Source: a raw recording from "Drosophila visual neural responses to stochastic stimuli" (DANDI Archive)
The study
The authors change ion channel expression in single cell types of the fly motion-detection circuit and ask how the timing of excitatory and inhibitory inputs sets speed tuning. T4 (light edges) and T5 (dark edges) are direction-selective; Mi1 is one of the excitatory inputs to T4.

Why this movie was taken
It is one of many recordings comparing manipulated flies with genetic controls. This living female overexpresses the potassium channel slowpoke in Mi1. Two-photon imaging of the optic lobe shows GCaMP6f in T4 and T5 neurons (brighter when calcium rises). Left: fluorescence at fixed contrast. Right: dF/F against each pixel's 25th percentile in this clip, from -33% (black) to +370% (white), dim pixels damped. The clip is the first 59.69 s of a longer session: 780 of 12762 raw frames, 4 averaged per movie frame (about 0.31 s), assuming 13 Hz; the file's series header says 3 Hz, taken to be an error. Visual stimuli were used, but what was shown and when is not stored. Frames appear already motion-corrected, so black margins and jumps can occur; horizontal stripes or uniform flicker are probably stray stimulus light. No scale, and nothing in the frames is labelled. Orientation may be rotated or mirrored.

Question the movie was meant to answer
When and where does calcium change in T4 and T5 neurons of a fly with altered Mi1 during a session of visual stimulation?

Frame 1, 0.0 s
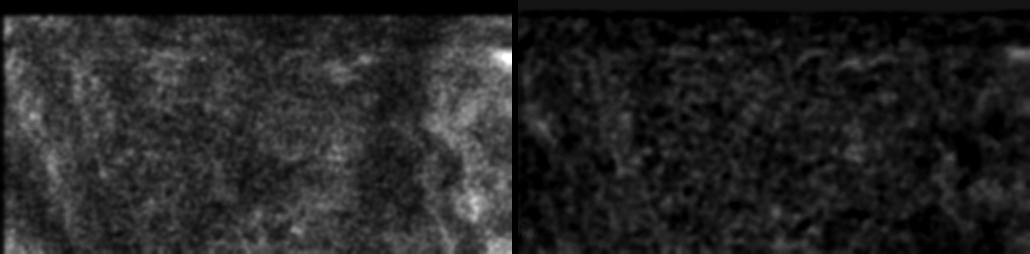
T4 and T5 neurons compute the direction of local motion in the fly's optic lobe. From other work, T4 dendrites sit in the innermost medulla layer and T5 dendrites in the first lobula layer. Both send axons to the lobula plate, which has four layers, each for one preferred direction [PMC7069908]. A T4 cell becomes direction-selective by combining inputs that differ in position and timing: fast excitation from Mi1 and Tm3, flanked by inhibition from cells such as Mi9 and Mi4. Slowpoke is a calcium-activated potassium channel, so extra copies in Mi1 probably hasten its repolarization and shorten the excitation T4 receives, which could shift T4's speed tuning. T5 gets its main excitation from Tm cells instead, so it should be less directly affected.

At the start the population is close to rest. GCaMP6f outlines a thin band at one edge, a broad, dim neuropil, then a darker gap and a brighter region with rounded bodies. This order would fit T4 dendrites, lobula plate terminals and the layer of T4/T5 cell bodies, which lies behind the lobula plate [PMC6797552], but the labels are a guess. The resting brightness mostly reflects indicator amount and resting calcium, because dF/F is low nearly everywhere. The faint patches near the band are barely above the noise, so they could be weak activity but show no coordinated motion response.

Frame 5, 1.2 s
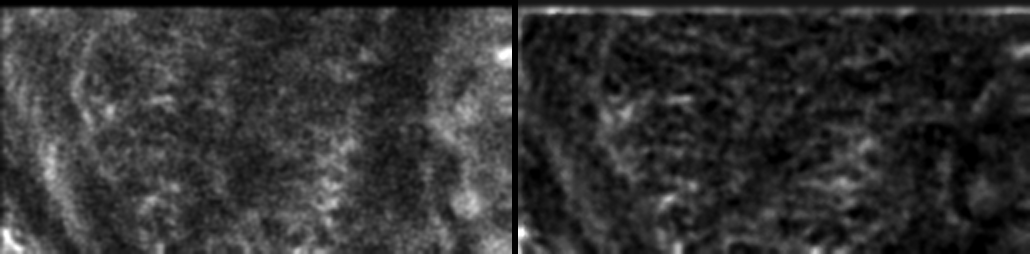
The T4/T5 population gives no clearly calcium-driven response yet. Within about 0.3 s, dF/F climbs in a patch of the broad neuropil beside the dark gap and in several spots and short strands nearer the far-edge band, and these are still raised at 1.2 s. The whole tissue shifts at the same moment, fine processes sharpen abruptly, and the raised spots hold fixed places instead of travelling. Structures that have moved or come into focus would look like this without any change in calcium.

Movement may not be the whole story. When the shift is allowed for, more than half of the raised area remains, mainly the gap-side patch and one group of spots. A few neurites there may have received input, and scattered patches would fit local contrast driving some retinotopic columns and not others, but the stimulus is unknown and a focus change would also survive this allowance. The bright region beyond the gap shows little net rise. Nothing here isolates an effect of slowpoke in Mi1.

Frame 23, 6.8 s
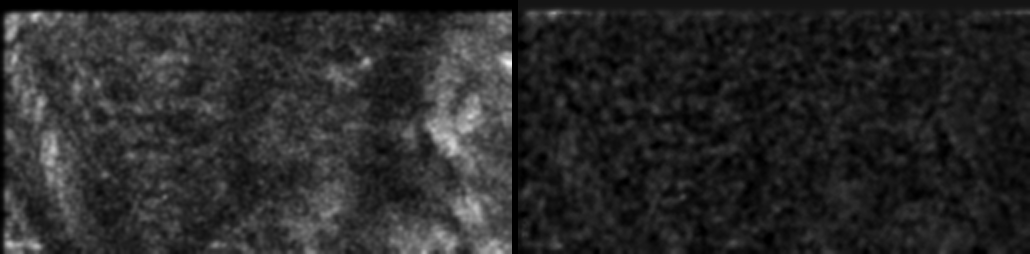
The T4/T5 population settles back to rest. The patch beside the gap and the scattered spots stay raised to about 2 s, weaken by 3 s and are nearly gone by 4 s. The tissue returns to its usual position over the same period, the sharp fine processes fade with it, and so does an artefactual rise along the image margin. Much of the fall is therefore movement. If part of the rise was calcium, excitatory drive had ended and pumps and exchangers were clearing it.

Near 4.9 s, a narrow segment of the band at the edge far from the gap brightens while most of the neuropil stays quiet, and it has largely faded a second later. GCaMP6f could follow this course, so a few neurites may have received a short input. However, the same segment also brightened near 1.8 and 3.7 s while the tissue was shifting, so a process moving in and out of the focal plane is at least as likely. By 6.8 s dF/F is low throughout, and the changed shapes beyond the gap suggest tissue movement rather than activity.

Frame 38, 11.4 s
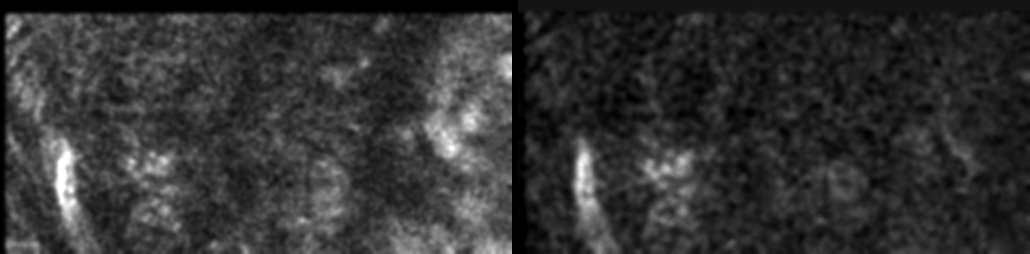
A group of T4/T5 neurons has probably received strong local excitation, producing the clearest calcium response so far, and the response is already moving. At 10.5 to 10.8 s it starts in the broad neuropil at one field limit, as an intense cluster nearer the far-edge band and a smaller one nearer the gap. By 11.1 s the main cluster reaches inward, and by 11.4 s patches deeper in the neuropil and a long segment of the band are bright, while the cluster at the limit has dimmed. The fluorescence itself increases and most tissue stays low, so movement alone is unlikely to explain this.

The inward step is what a local moving edge would produce on a retinotopic map, though stimulus timing is unknown. Two clusters side by side across the neuropil would fit terminals in different lobula plate layers. The band could be T4 dendrites in the innermost medulla serving the same part of visual space, but that identification is a guess.

Weaker patches came and went from 8.3 to 10.5 s, including fine processes at 9.2 s, perhaps smaller inputs. The thin line beyond the gap is probably a tissue edge shifting. Slowpoke's effect cannot be separated without a control.

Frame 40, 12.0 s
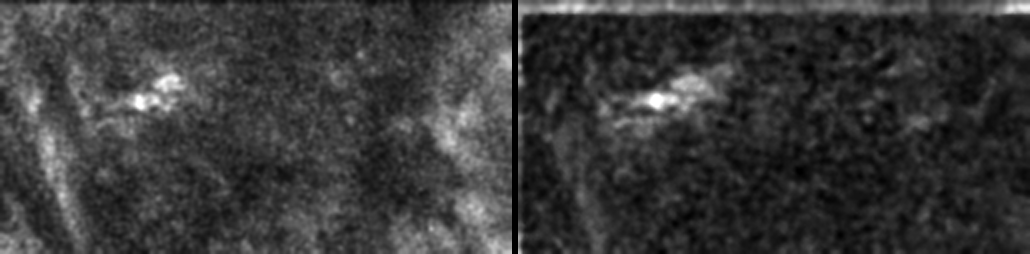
Calcium activity moves to a different group of T4/T5 processes within about 0.6 s. The band segment and the patches beside it are fading by 11.7 s, as a new group of processes rises farther along the broad neuropil. By 12.0 s this group forms an intense strand running from near the band toward the gap, bright in both fluorescence and dF/F, while the earlier patches are almost back to baseline. Excitation of the first cells probably ended as their neighbours were recruited. A retinotopic map would show this when a moving edge crosses successive columns, and the stepwise shift in one direction fits a sweep.

The band, however, shows only a faint, uncertain rise farther along, so the suggested pairing of dendrites and terminals is not confirmed. The tissue also moves here, shifting the band and doubling its outline in dF/F, so focus changes may explain part of the band's fading. The bright neuropil beyond the gap shifts far less than the activity, so sideways displacement alone cannot account for the strand.

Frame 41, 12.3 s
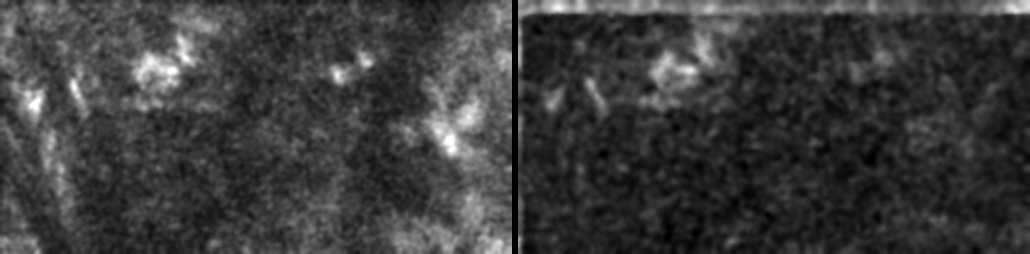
Calcium activity leaves the strand's brightest part and appears in adjoining T4/T5 processes within about 0.3 s. The intense spot drops away, while a ring-like cluster and a separate branch rise just farther along the neuropil. Landmarks near and beyond the gap barely move sideways, so displacement alone does not explain the shift. Neighbouring cells were probably recruited in turn, as a passing edge would do on a retinotopic map, but a change of focus could also reveal different branches of the same cells.

Two short segments at and beside the far-edge band also brighten, roughly level with the cluster. This modestly supports the dendrite–terminal pairing I guessed earlier, although their sharp outlines could mean they entered focus. Spots near and beyond the gap sharpen in fluorescence with little dF/F, and the band's false outline fades, so the tissue is probably returning to its usual plane rather than those neurites responding.

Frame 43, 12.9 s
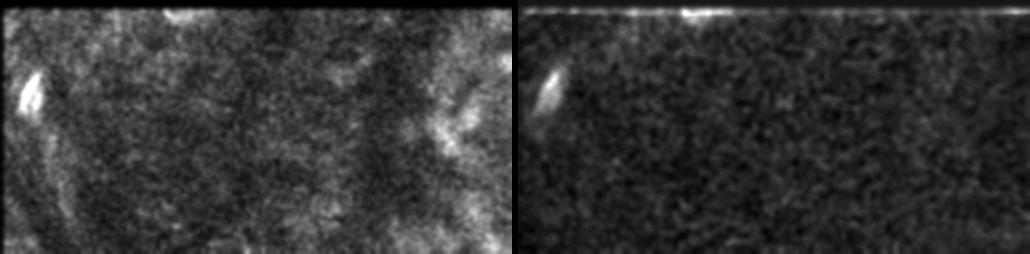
Calcium activity continues along the T4/T5 neuropil, leaving the ring-like cluster and its branch within about 0.3 s as an intense patch appears farther along, at the limit of the imaged field. By 12.9 s that patch has mostly faded or passed out of view, so the response has crossed the field in about two seconds. A third step in the same direction strengthens the case for a moving stimulus recruiting successive columns. Landmarks beside the gap move little, so displacement alone is unlikely, although a focus change could contribute to so abrupt a switch.

The far-edge band still responds while the neuropil beside it falls quiet: one short segment keeps brightening and lengthens along the direction of the sweep. Dendrites should not lag their own terminals, so an offset between the two retinotopic maps is the likeliest reason, with the neuropil's matching terminals lying farther along, in part beyond the field. Other flies of this dataset, two of them genetic controls, have a similar band that is also active in this passage. T4 dendrites therefore remain a good guess for the band, although other T4/T5 cells are possible.

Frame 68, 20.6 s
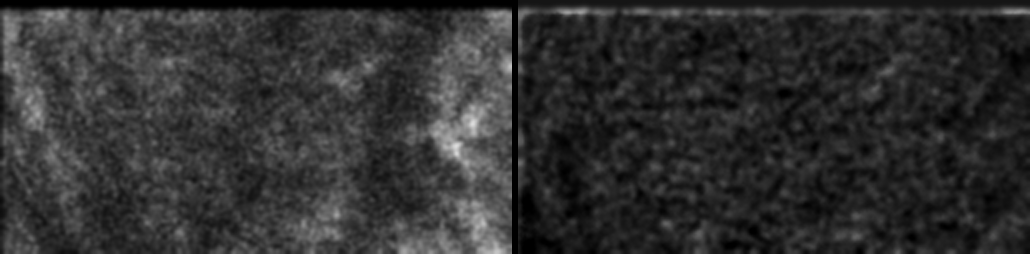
The T4/T5 population returns to rest after the sweep and stays quiet for about seven seconds. The active segment of the far-edge band loses most of its signal by 13.5 s, leaving only a faint trace, and the last patch at the imaged limit is also gone. The band's outline remains visible at 14.2 s, so the segment probably did not just leave focus. Its calcium most likely fell as excitation ended and pumps and exchangers cleared it, at a pace GCaMP6f could report.

In other recordings, T4 and T5 respond little when nothing moves, so this silence fits a pause, a static display or motion outside the imaged columns. It also supports reading the earlier sequence as one stimulus-driven episode rather than ongoing spontaneous activity. One small spot in the neuropil and one on the band brighten near 17.5 to 17.8 s, as the tissue rocks slightly, so focus probably explains them. The weak dF/F beyond the gap from 16.6 to 19.4 s follows a bright landmark that changes shape, so it is also probably tissue movement. Without a control, the decay cannot be linked to slowpoke.

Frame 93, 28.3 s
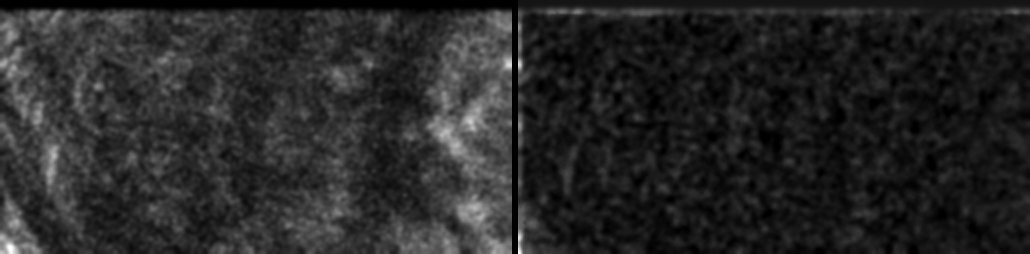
A second spread of calcium crosses the T4/T5 neuropil, ending the silence after the first sweep. At 23.1 to 23.4 s, faint spots rise in the neuropil near the field limit where the first sweep began. By 23.7 and 24.0 s activity is a diffuse cluster midway across, with a weaker patch nearer the gap. At 24.3 s it is a bright group farther along, at 24.6 s a branched cluster near the opposite limit, and by 24.9 s only a remnant at that limit. The direction, the roughly two-second crossing and the strip of neuropil nearer the band all match the first sweep, about 12 s earlier. This would fit an edge moving the same way again and exciting the same directional layer. Landmarks barely move, so displacement does not explain it. Another slowpoke fly and two genetic controls also respond near 24 s, which points to the stimulus rather than spontaneous activity.

The far-edge band shows no matching response, although a thin oblique neurite beside it brightens at 24.0 and 24.3 s. If the band is T4 dendrites, a dark edge driving only T5 would explain its silence, because T5 dendrites lie elsewhere. The band's rise at 26.2 to 26.8 s accompanies a shape change beyond the gap, so movement is likelier. The neuropil is again at rest from 25.2 s.

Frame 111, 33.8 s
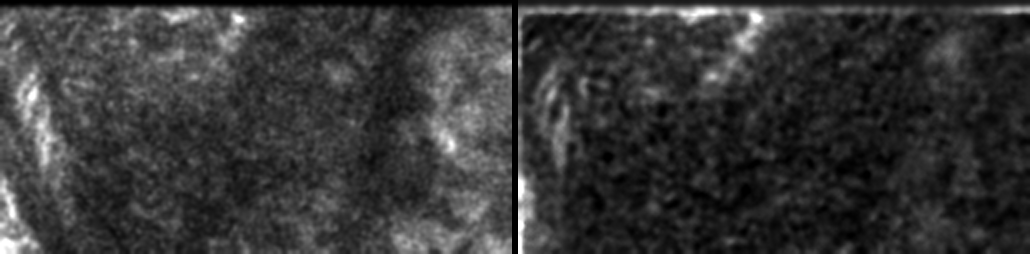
T4/T5 neurons receive one small, isolated input and then begin a new strong response. At 30.2 s, calcium rises in a compact cluster next to the far-edge band and is back to baseline by 31.1 s, a pace GCaMP6f could follow. The band shows only a faint rise with it. At 32.6 to 33.2 s a short band segment brightens while the neuropil stays quiet, but the tissue beyond the band brightens too, so movement may explain much of this.

At 33.5 s a spot appears at the field limit where the two earlier spreads ended, and by 33.8 s it has become an oblique strand reaching into the neuropil, in both fluorescence and dF/F. Much of it lies nearer the gap than the strip used by those spreads, so a different set of terminals, perhaps another lobula plate layer, is probably being driven. A landmark beside the gap hardly moves, so displacement alone is unlikely, though a focus change could contribute. Columns outside the field may also be active. The band's raised, doubled outline is less convincing, because the band has shifted and changed shape. The response has gone only a short way inward, so its direction is not yet secure.

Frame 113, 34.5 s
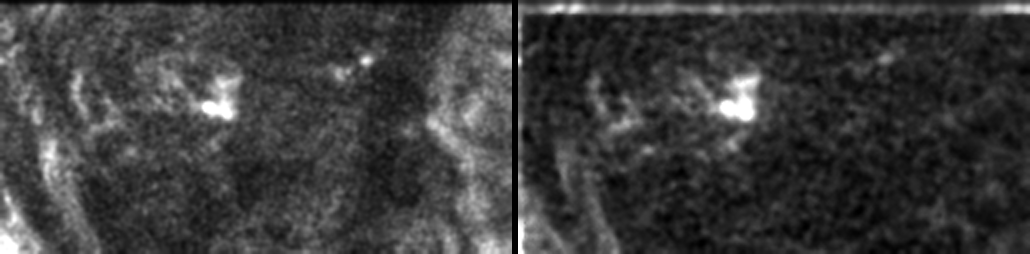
A third spread of calcium through T4/T5 processes is under way, and it runs opposite to the first two. The strand at the field limit fades within about 0.3 s as a ring-like cluster of branches lights up deeper in the neuropil. By 34.5 s the cluster's outer part has weakened, while its inner end has merged into an intense patch. The strongest activity lies in a strip nearer the gap than the one that dominated the earlier spreads. T4 and T5 terminals in one lobula plate layer share a preferred direction, so two adjacent strips answering opposite directions suggest that an edge is now driving a neighbouring layer.

A curved process beside the far-edge band rises at 34.2 s, and adjoining branches farther inward follow, so a second zone shifts the same way. The first step is less secure, because spots near the gap sharpen and shift slightly at the same moment. Those spots then hardly move as the patch intensifies, so that second rise is better explained by calcium. The band is raised but displaced and doubled, so how much of its signal is activity remains unsettled here.

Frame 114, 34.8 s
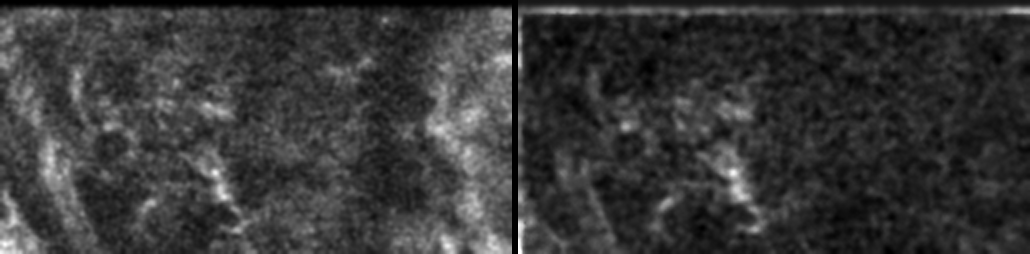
Calcium activity probably moves on to the next group of T4/T5 processes, continuing the spread that began at the field limit. Within about 0.3 s the intense patch drops to a faint remnant, while a branched strand lights up beyond it, in both fluorescence and dF/F. A short process nearer the far-edge band rises roughly level with the strand, so two zones again shift together, away from the limit where the response started. A third step in one direction strengthens the reading of an edge recruiting successive columns, with excitation ending in the cells it has passed.

The patch's loss is rather fast for GCaMP6f decay alone. Spots beside the gap also dim now with little sideways shift, so a change of focus probably exaggerates the drop and may reveal some of the new branches. The band still shows only a thin displaced outline, so no matching response there is established.

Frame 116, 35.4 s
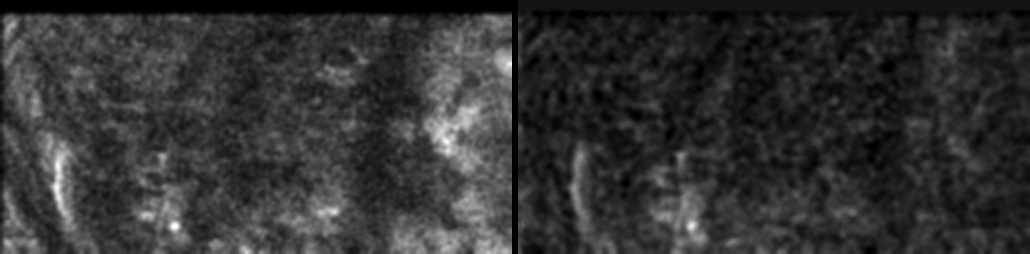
The third spread through T4/T5 processes is reaching the field limit opposite its start. By 35.1 s calcium has left the near end of the branched strand and remains in its far end and in a fainter group nearer the far-edge band. By 35.4 s the strand is quiet, while that group, with one intense spot, is strong close to the limit. The direction matches the earlier steps, as a moving edge would produce. The group lies in the strip that dominated the two earlier, opposite spreads, so this edge also excites some terminals outside the strip it drives best.

A narrow segment of the band brightens at 35.1 s and is still bright at 35.4 s, together with the neuropil group. The band was also active in the first spread but not in the second. If the band is T4 dendrites, the first and third edges were probably bright and the second dark, with T5 carrying that response.

The processes beside the gap change shape, so a focus shift may sharpen the band and exaggerate the strand's loss. Brighter fluorescence along the band makes a calcium rise there likely.

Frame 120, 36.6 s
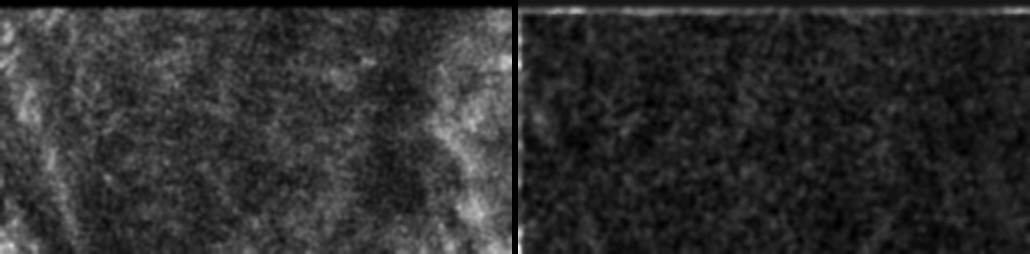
The T4/T5 population returns to rest as the third spread ends. By 35.7 s the group near the far-edge band keeps only a faint trace of its intense spot. The band segment has lost most of its signal too, with a weak remnant toward the field limit where the spread was heading. By 36.0 s both are at baseline and stay there. Excitatory input has probably stopped because the edge left the imaged columns, letting pumps and exchangers clear calcium.

Most of the drop takes one time step, fast for GCaMP6f decay alone. Processes near the gap blur and the image margin shifts at the same moment, so a focus change probably exaggerates it. The band's outline remains, broader and dimmer.

Band and neuropil fall together, as dendrites and terminals of the same cells should when one edge leaves their shared part of visual space. The quiet that follows supports a discrete, stimulus-driven episode, but slowpoke's role remains untested.

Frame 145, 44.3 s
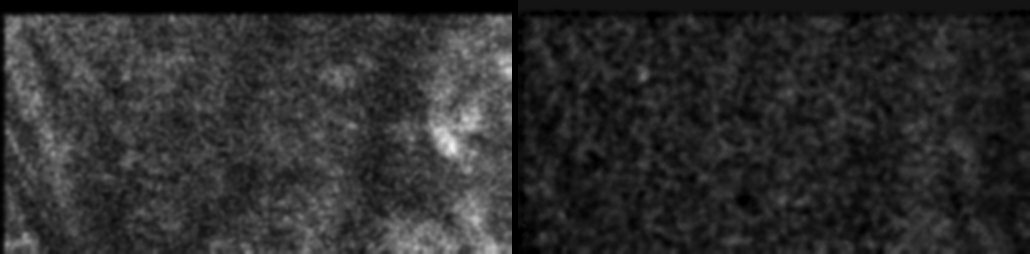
The T4/T5 population stays near resting calcium for about eight seconds after the third spread. dF/F remains close to the noise across the broad neuropil and the far-edge band throughout, apart from faint, brief traces on the band that come with slight tissue shifts. As after the first sweep, a long quiet follows a response of about two seconds. This fits neurons that need moving contrast to depolarize, with a pause, a static display or motion outside the imaged columns as possible reasons.

At 44.3 s one small spot in the neuropil rises slightly. It could be a few neurites receiving weak input, but it is barely above the noise. The landmark beyond the gap becomes more compact and brighter with only weak, diffuse dF/F, while the band also shifts and changes outline, so tissue movement explains this better than calcium. The silence says nothing about slowpoke in Mi1: two genetic control flies from this dataset are also largely quiet over the same stretch.

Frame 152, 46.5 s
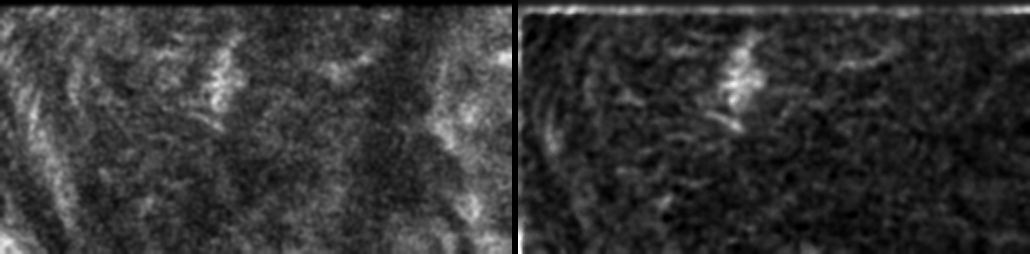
A fourth spread of calcium begins in T4/T5 processes and ends the quiet. Calcium stays at rest through 45.5 s, and the weak spot of 44.3 s does not persist, so it was probably noise. By 45.8 s a few faint spots and short strands rise near the field limit where the third spread started. By 46.2 s a compact, intense cluster forms there, and by 46.5 s activity reaches deeper into the neuropil as a branched strand with a thin process beyond it. The inward shift has the direction of the third spread and the cluster lies in the same strip nearer the gap, so an edge moving the same way is probably exciting the same directional layer. The two starts are about 12 s apart, and both genetic control flies also respond near 46.7 s, so a repeating stimulus is likely.

Spots near the gap sharpen at 45.8 s with little dF/F, then shift slightly as fine processes appear across the neuropil, so a focus change probably contributes to the strands. The cluster's much larger rise favours calcium. The far-edge band's weak rise accompanies its shift and sharpening, so a response there remains unproven.

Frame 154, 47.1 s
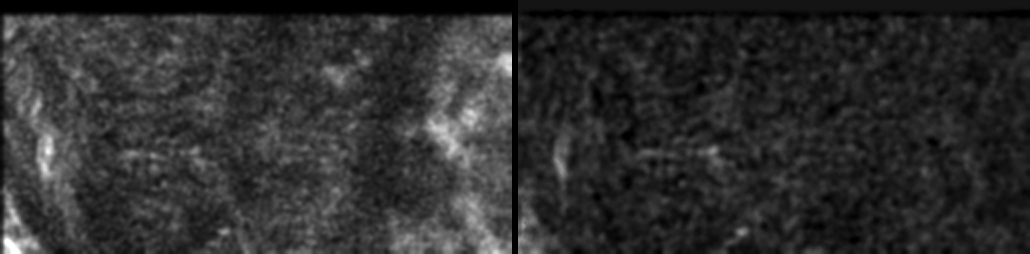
The fourth spread crosses most of the T4/T5 neuropil in little more than a second, weakening as it goes. By 46.8 s the intense cluster has dropped to a diffuse remnant, while two smaller patches rise deeper in the same strip. By 47.1 s these are nearly gone, leaving a thin row of faint spots farther along, reaching toward the far-edge band, and one small spot near the opposite field limit. The steady advance fits excitation passing to successive columns, as in the third spread, though with fewer or more weakly driven terminals. At 47.4 s the neuropil had not yet been seen, so whether the last spots persist is open.

A short segment of the band brightens at 47.1 s, in both fluorescence and dF/F. It is far smaller than the band's response in the first and third spreads, it is the segment that also rose between responses as the tissue moved, and the tissue beyond the band is brighter too. Movement is therefore the likelier cause, and the band is probably silent, as in the second spread. A dark edge driving T5 but not T4 would explain this. The tissue shifts, blurs at 46.8 s and sharpens again at 47.1 s, so a focus change probably speeds the cluster's apparent loss.

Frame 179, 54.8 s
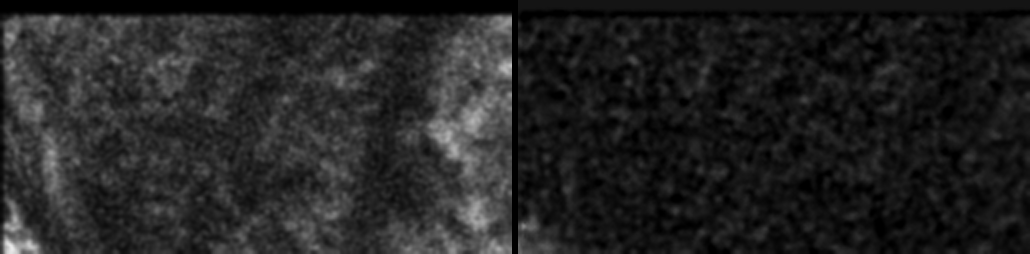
The T4/T5 processes in the broad neuropil return to rest and stay quiet. The weak chain and the spot at the field limit are already gone by 47.4 s, and no further activity crosses the neuropil up to 54.8 s, so the fourth edge has probably left the imaged columns.

The far-edge band behaves differently. Its weak signal is near baseline by 49.5 s, and then a narrow segment close to the one raised at 47.1 s brightens on and off from 50.8 s, most strongly at 52.3 s. It is weaker at 53.5 s and gone by 54.8 s. Raw fluorescence and dF/F rise together and landmarks beyond the gap hardly move, so some input to these neurites is possible. However, the tissue beyond the band brightens over the same seconds, the flicker returns to a segment that sharpened before without a partner in the neuropil, and two genetic control flies show no response at this time. A local shift or focus change at this edge is therefore the likelier cause, and the episode does not bear on whether band and neuropil belong to the same cells.

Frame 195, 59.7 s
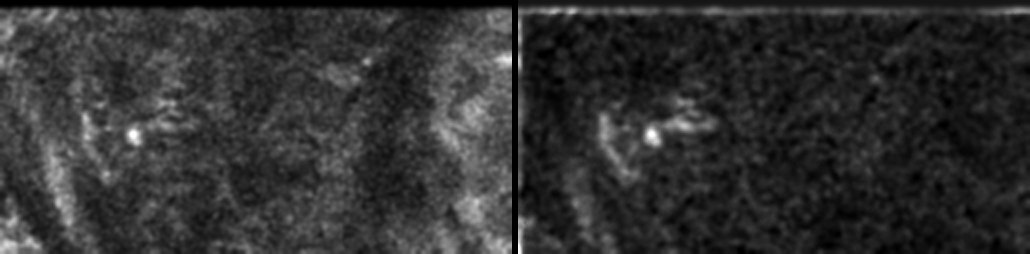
A fifth spread of calcium crosses T4/T5 processes as the clip ends, breaking eleven seconds in which the neuropil stayed near rest. By 58.8 s a compact cluster lights up at the field limit where the first two spreads began, on the side nearer the far-edge band. It spreads inward at 59.1 and 59.4 s, and by 59.7 s it is quiet while an intense spot, a branched strand and an angled process beside the band are raised well inside the neuropil, in both fluorescence and dF/F. Direction and strip match the first two spreads, so the edge has probably reversed and drives the first directional layer again. A long stretch of the band brightens at 59.4 s, before the sharpening of 59.7 s, which suggests that T4 dendrites take part, as with a bright edge.

The tissue shifts and sharpens at 59.7 s, so focus may reveal some fine branches. The five spreads start about 10 to 13 s apart, and genetic control flies respond close to the same times, so their schedule almost certainly comes from the stimulus. Overall, this fly's T4/T5 neurons give brief, local, direction-specific responses separated by quiet. Whether slowpoke in Mi1 alters their size or speed tuning needs many flies and the stimulus record.

